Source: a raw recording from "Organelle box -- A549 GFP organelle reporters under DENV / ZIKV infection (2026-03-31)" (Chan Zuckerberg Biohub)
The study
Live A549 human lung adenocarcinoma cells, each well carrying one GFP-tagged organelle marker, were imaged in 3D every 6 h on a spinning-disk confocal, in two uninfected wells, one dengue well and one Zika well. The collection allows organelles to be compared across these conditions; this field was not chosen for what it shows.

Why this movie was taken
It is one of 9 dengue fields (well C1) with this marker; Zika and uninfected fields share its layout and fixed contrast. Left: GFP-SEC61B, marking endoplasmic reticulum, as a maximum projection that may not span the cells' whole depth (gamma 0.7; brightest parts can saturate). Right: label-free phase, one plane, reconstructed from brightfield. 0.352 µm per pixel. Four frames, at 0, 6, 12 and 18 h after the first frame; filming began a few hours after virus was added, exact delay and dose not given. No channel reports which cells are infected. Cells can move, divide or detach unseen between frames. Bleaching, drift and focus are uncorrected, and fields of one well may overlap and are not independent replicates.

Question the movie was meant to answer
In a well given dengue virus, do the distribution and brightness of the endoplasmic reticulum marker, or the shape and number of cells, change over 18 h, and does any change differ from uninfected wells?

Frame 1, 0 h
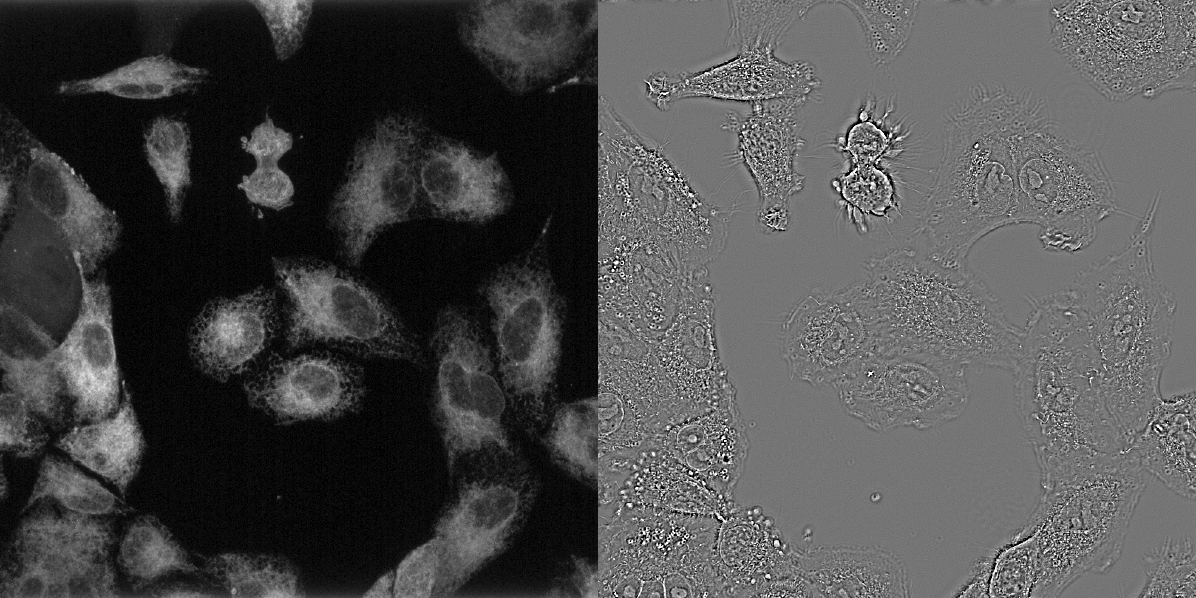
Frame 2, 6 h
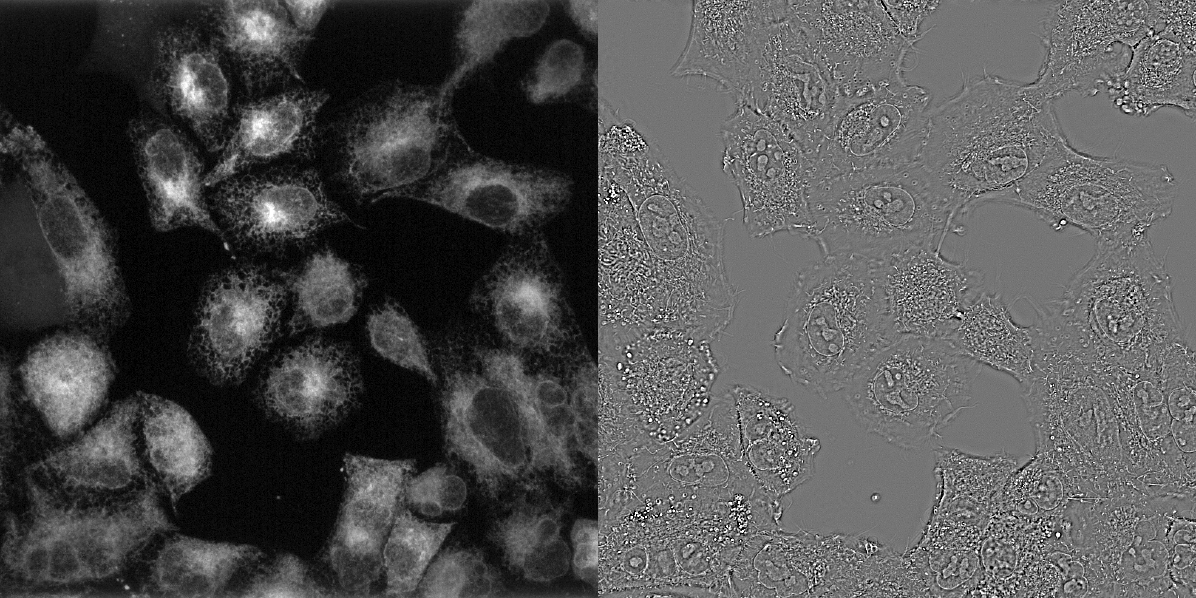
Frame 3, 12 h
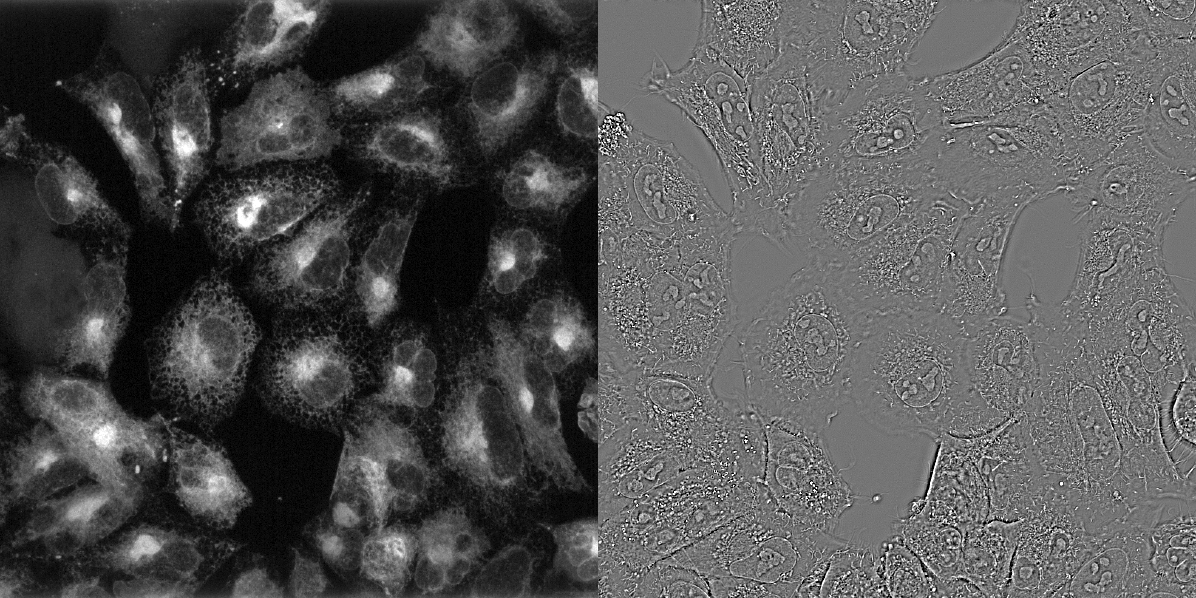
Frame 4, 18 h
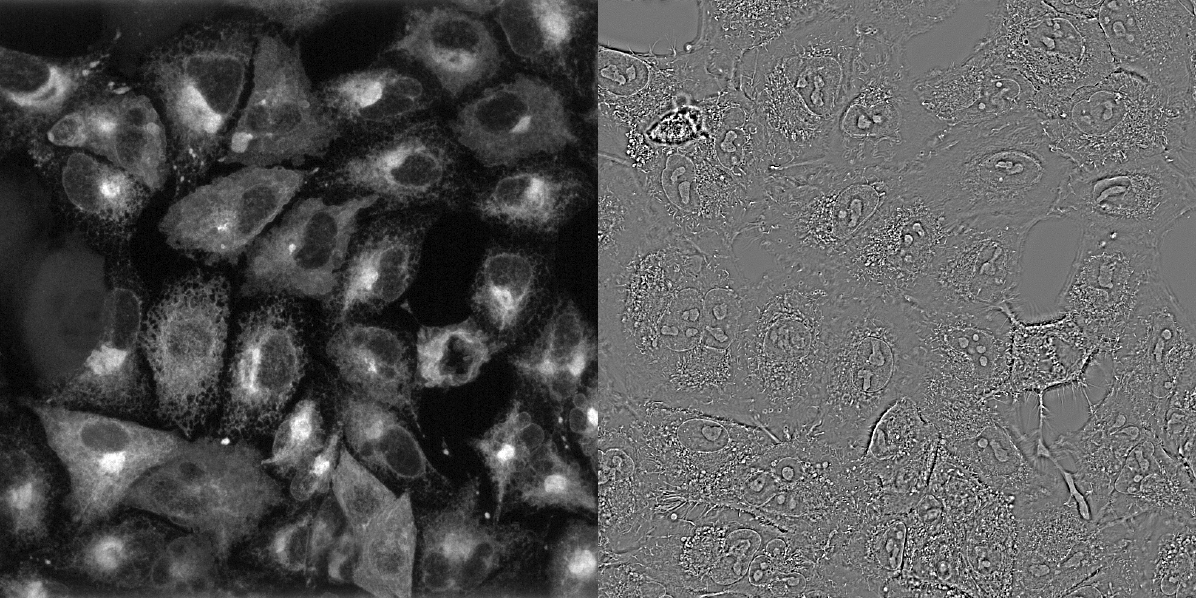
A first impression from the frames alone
Compact ER masses appear in many cells within one 6 h interval. Compact SEC61B foci rise from about 4 to about 25 between 6 and 12 h while the peripheral network stays connected. Examined uninfected fields have none or one, and another dengue field rises from 0 to 33 over the same interval. Inference: the near-synchrony fits a single round of infection reaching the same stage better than slow cell-to-cell spread. A well-wide stimulus such as medium change, stress or interferon signalling could also synchronise cells, and only one dengue well exists.

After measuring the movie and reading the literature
Dengue-well cells gather ER beside the nucleus
In the dengue well, about 24 of 34 cells in this field show a bright clump of endoplasmic reticulum marker beside the nucleus by 12 hours of filming, a known kind of flavivirus effect that also appears in the Zika field opened and in neither uninfected field opened.

What could not be tested comes first: no channel shows infection, cells were not tracked, z-stacks are not available, and all dengue fields share one well. The cause is therefore inferred.

The observation stands. By 12 h about 24 of 34 interphase cells in the main field have a compact bright endoplasmic reticulum (ER) mass beside the nucleus (hand count, unblinded), against about 5 of 30 with looser bright concentrations at 6 h. A second dengue field has about 33 of 42, and two uninfected fields 0 of about 35 and 0 of about 25. A relative-brightness detector gives 2, 4, 26 and 32 objects over the four frames in the main field, 0/0/30/27 and 0/9/41/50 in two more dengue fields, 1/5/18/17 in a Zika field, and never more than 1 in uninfected fields. It finds 10 of 20 planted discs, so its counts are incomplete. Correcting for cell area keeps the pattern, as does blurring every frame.

A maximum projection can make a thick perinuclear region look brighter, and its intensities do not sum to amount of ER. An equally crowded uninfected field has none, which argues against thickness, but height was not measured. Measurements against a clean result: uninfected fields have 5-13 objects at a looser threshold (44-50 in dengue at 12 h), one uninfected field exceeds the dengue fields at 0 h on the second measure, and the main field is sharpest at 12 h. None removes the difference.

Two statements are narrowed. The 6-12 h rise is the steep part of a ramp: area fraction 0.15, 0.76, 2.33, 2.40% in the main field. And the peripheral network, though visible around many cells, is not visible in some diffuse cells at 12-18 h.

The likeliest cause is concentration of ER into perinuclear flavivirus compartments. The nearest paper opened, PMC10754076, shows this live for Zika in HeLa cells with viral proteins in the clusters and a rapid population rise from 16 h post infection, and states that dengue behaves likewise. PMC9640912 shows perinuclear ER intensity rising in living dengue-infected cells. PMC7708840 shows dense Sec61beta-GFP overlapping viral RNA in Zika.

One round of infection fits the timing, and second-round dengue in A549 was read as mostly later (PMC4697809). But DENV_2 and Zika keep rising to 18 h, and about 10 of 34 main-field cells lack a compact mass at 12 h, so tight synchrony is not shown. A well-wide inoculum or interferon effect remains possible. What is left as new is the cell line and marker.

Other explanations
1) Effect of inoculum, medium or stress on the whole well, without replication. For: many cells at once; no inactivated-virus or mock-inoculum control is described and only one dengue well exists. Against: also in the separate Zika well, and resemblance to published compartments. Not excluded; about 8%.
2) Interferon or other paracrine signal. Uninfected neighbours cannot be identified, so untestable here; nothing I read describes it making dense ER masses. About 5%, overlapping with 1.
3) Crowding or cell thickness stacking ER in the projection. Against: uninfected2_6 at 18 h has cell fraction 0.84 against 0.76 in the main field at 12 h, and 0 objects. About 2%, since cell height was not measured.
4) Focus, gain, saturation. Against: blur test, saturation, uninfected wells at the same contrast. About 1%.
5) Slow cell-to-cell spread sets the timing. Part of the later rise (DENV_2, Zika) may be this. About 15% as main cause.
6) GFP-SEC61B clumping by itself: 0 of about 60 uninfected cells at 12 h; a marker effect that needs infection is not excluded.

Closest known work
Nearest: PMC10754076 (opened, passages). Live ER imaging in Zika-infected HeLa; ER clusters with NS1, NS2B, NS3, NS4B merge into a perinuclear main compartment; >80% of infected cells at 32 hpi; rapid population rise from 16 hpi with viral RNA; remaining ER sparser; text says dengue likewise replicates there (Fig. S2, not seen). Same: dense juxtanuclear ER, time course, abrupt population rise. Differs: HeLa, another ER marker, viral markers present.
PMC9640912 (opened): live DENV in U2OS, protease reporter from about 8 hpi, half maximum about 14 hpi, perinuclear ER intensity rises. Differs: cell line; intensity, not compact masses.
PMC7708840 (opened): Zika in U87 at 48 h, dense crescent of Sec61beta-GFP overlapping dsRNA. Same kind of marker; fixed cells, Zika.
PMC4697809 (opened): DENV spread in A549 by live reporter. Timing only.
PMC6971992 (not opened, search abstract only): review of Zika and ER.
Left as new: A549 cells with SEC61B under dengue, paired with phase; no new kind of result.

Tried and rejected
Rejected as explanations: saturation, focus (blur to 2 and 4 px), confluence, one arbitrary threshold (six thresholds). Rejected as a method: absolute brightness, because ordinary bright uninfected cells pass. Withdrawn from my first draft: that flat mean GFP (0.155/0.156/0.151/0.153 in the main field) proves redistribution; in a maximum projection brightness is not additive, so it argues only against a global gain change. Also narrowed: "plateau" from 12 to 18 h holds for area fraction in DENV_6 and DENV_4, not for DENV_2 or Zika. By eye, phase showed no evident counterpart of the masses. Not opened (limit of five): DENV_0 (later frames out of focus), ZIKV_3, uninfected1_3, uninfected2_5. Not possible: tracking, cell height, infection status.

